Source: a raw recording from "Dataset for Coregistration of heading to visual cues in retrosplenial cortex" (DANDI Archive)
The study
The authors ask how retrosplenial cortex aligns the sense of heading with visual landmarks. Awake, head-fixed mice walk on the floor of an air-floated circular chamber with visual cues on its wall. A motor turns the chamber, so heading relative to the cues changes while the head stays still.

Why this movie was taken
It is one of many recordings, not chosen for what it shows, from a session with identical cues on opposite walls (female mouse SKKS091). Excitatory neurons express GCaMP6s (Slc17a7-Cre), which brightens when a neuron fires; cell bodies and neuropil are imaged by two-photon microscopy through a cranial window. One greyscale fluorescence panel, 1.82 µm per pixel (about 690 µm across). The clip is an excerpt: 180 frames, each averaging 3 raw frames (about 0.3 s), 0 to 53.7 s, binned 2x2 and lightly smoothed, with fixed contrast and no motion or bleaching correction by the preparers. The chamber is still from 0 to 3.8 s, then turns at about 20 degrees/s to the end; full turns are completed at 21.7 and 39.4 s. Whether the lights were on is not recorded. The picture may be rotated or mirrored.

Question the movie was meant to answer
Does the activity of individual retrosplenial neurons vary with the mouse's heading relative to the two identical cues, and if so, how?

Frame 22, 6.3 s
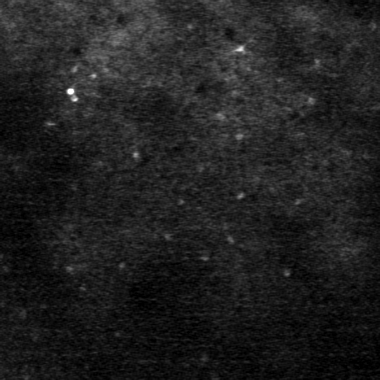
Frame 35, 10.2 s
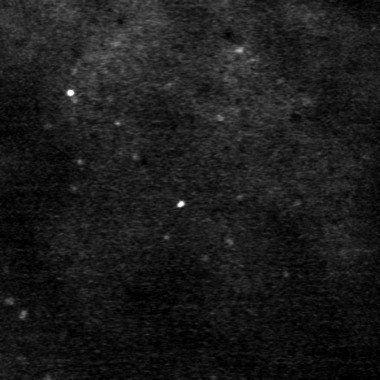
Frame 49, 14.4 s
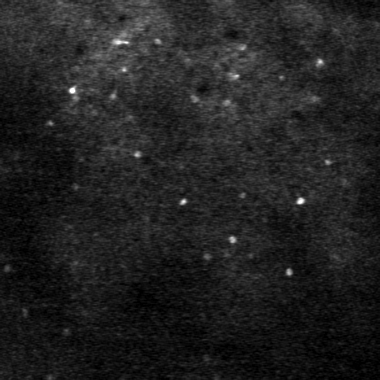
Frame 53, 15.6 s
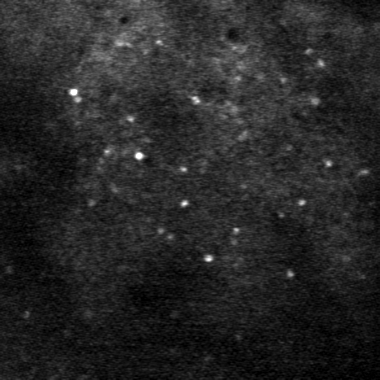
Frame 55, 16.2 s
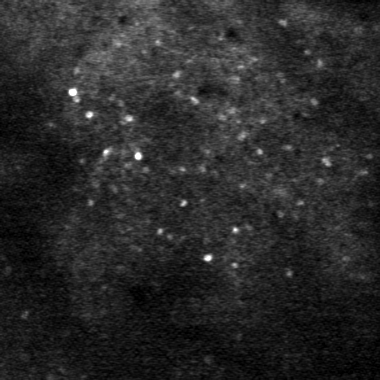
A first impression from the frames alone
Several events of the first turn recur in the same order about 36 s later, close to two full turns, with the second turn skipped. Seen, with times from the notes and sheets: the brief responder lights at about 4.8 s and again at 40.8 s. The middle neuron begins at about 8.4 s and again at 45.0 s. The elongated process and central newcomer are strongest near 15.0 and 51.6 s. The brief responder with the lower-centre neuron is bright at 15.6 and 52.2 s, and the cell about 60 µm from the brief responder is bright at 16.2 and 53.1 s. All these lags are about 36 to 37 s, against roughly 35.5 s for two turns. At the one-turn times the middle neuron is dark and the process, newcomer and lower-centre neuron show no comparable event. The summary compared activity half and one turn later, not two. Inference: a heading- or chamber-angle-linked sequence may be expressed only in an engaged or moving state, present on turns 1 and 3 and absent on quiet turn 2. Caution: I picked the matches after seeing the movie. Some third-turn activity has no first-turn match (the tapered neuron near 46 to 52 s, and the neighbour of the brightest cell from 47 s). Some matched cells share one movement event, so they are not independent.

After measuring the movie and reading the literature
A repeated cell surge matches repeated brain movement
In one clip, 39 of 130 mouse brain cells took part in both of two bursts about 37 seconds apart, in a similar order, but the brain also shifted under the microscope in a similar way both times, so the clip does not show that the mouse's heading caused the repeat.

Mouse retrosplenial neurons were imaged while the walls turned around a head-fixed mouse. The first reader saw events of the first turn return in the same order about two turns later, with the second turn skipped, and proposed a heading-linked sequence expressed only when the mouse is engaged.

What could not be tested comes first. There is no record of running, pupil or depth, and the excerpt holds one pair of surges, the second cut off by the end of the clip. Cause is therefore inferred.

The repeat itself is real. Of 130 measured cells, 39 rise in both surges (27.6 expected), with an onset rank correlation of 0.72. It is not exactly two turns. The same heading returns after 35.45 s, when 1 of the 39 cells repeats; 29 of 39 repeat at 36.6-37.2 s, and the listed surge pairs are 24-31 degrees further on. Outside the surges, repeated onsets number 10 against 7.1 by chance (p=0.19), and similarity between moving spells is no higher at matching heading than elsewhere.

The brain itself moves in a similar way both times. Within the surges, sideways displacement repeats best at 36.6 and 37.0 s on the two axes, and poorly at the heading lag. Over the whole clip this holds for one axis only. Background texture with cells masked out also matches between surges. At surge onset bright cells dim briefly, and their total light falls too, so blur is not the cause; I infer a change of focus.

Focus alone is not enough. After the first surge 28 of 39 shared cells fade over 0.9 s or more, as the indicator does after firing. Removing displacement statistically abolishes the same-heading similarity, but simply dropping fast-moving or poorly matched frames does not.

The skipped interval is a quiet spell, with image shift of 0.17 against 0.7 pixels per frame and few onsets. It straddles two turns, and the brief responder stayed bright into it. So dependence on movement is supported, by a proxy; dependence on heading is not established. None of 5 other movies shows a clear two-turn peak, though most are other mice.

Mao and colleagues reported repeated retrosplenial sequences during movement but not stillness; a heading version would be the only new part. The source paper reports heading tuning across rotations and corrects sideways motion; the passages read split nothing by movement. My best explanation is two similar movement bouts with firing and shifting focus mixed (about 70%); a movement-gated heading code remains possible (about 20%) and needs the full session.

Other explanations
1. Heading-linked code expressed only while the mouse moves (about 20%). For: both surges lie within about 25-30 degrees of the same heading; same cells and order; a 25-30 degree offset is within the width of ordinary heading tuning (inference). Against: 1 of 39 at the exact lag; no same-heading peak outside the surges; 0 of 5 other movies. By inference, one event falls within 30 degrees of another about 1 time in 6, before counting alternative lags.
2. Pure focus artefact, plane sweeping through steadily bright cells (about 5%). For: dimming and texture match. Against: 28 of 39 decay slowly; only 4 of 20 early cells bright at the partly similar plane.
3. Internally generated sequence unrelated to heading or movement (about 5%). Against: activity concentrated in moving spells.
4. Averaging, excerpting or splicing. No consecutive duplicate frames, and surges differ in cells. Averaging 3 raw frames could blur moving cells, but flux falls too; depth change within the average is still possible. Excerpting limits the clip to under three turns and cuts the second surge off at 53.7 s, so only one repeat can be seen and its later part is missing.

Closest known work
NEAREST: PMC5557927 (Mao et al. 2017, opened at passages): retrosplenial neurons fire in 'continuous, reproducible sequences during movement but not during stillness'. Same: area, two-photon imaging, repeated order when moving, silence when still. Differs: treadmill position over many laps. Left as new here: only a possible equivalent for chamber heading, which this clip does not establish.
PMC10082791 (source, opened): heading tuning in the same preparation; no movement gating found in the passages read.
PMC7064342 (Fischer et al. 2020, opened at passages): retrosplenial responses strongly reduced when the scene is decoupled from behaviour. Differs: virtual corridor, landmarks.
PMC7438634 (Powell et al. 2020, opened at passages): locomotion modulation of single retrosplenial neurons in light and dark. Differs: no heading sequence.
PMC7318612 (Ryan et al. 2020, opened at passages): depth motion of several microns gives false calcium signals and false links to running. Differs: synaptic boutons; it says somata are less affected by a few microns.
PMC9761682 (abstract only, not opened): symmetry shapes rat retrosplenial direction tuning.

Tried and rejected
Population autocorrelation against per-cell circular shifts gave a broad bump (r 0.08-0.11 at 720-750 deg, formally p<0.005), but this null destroys shared surges, so its p value is not evidence for heading; the peak also lies beyond 720 deg. Dropping fast-shift frames leaves r=0.08 at 720 deg, falling to 0.02 to -0.01 beyond; remaining frames are still displaced. The first texture correlation dipped to 0.54-0.55 at both surge onsets but could reflect active dim cells, so it was repeated on ROI-masked dark pixels. Motion blur as the cause of dimming was tested by wide-radius flux and rejected. A pure focus sweep was tested by decay times and by a similar-plane frame and is unlikely. Following cells into rec_16005561 failed. A check failed on a software error and was rerun as a check.

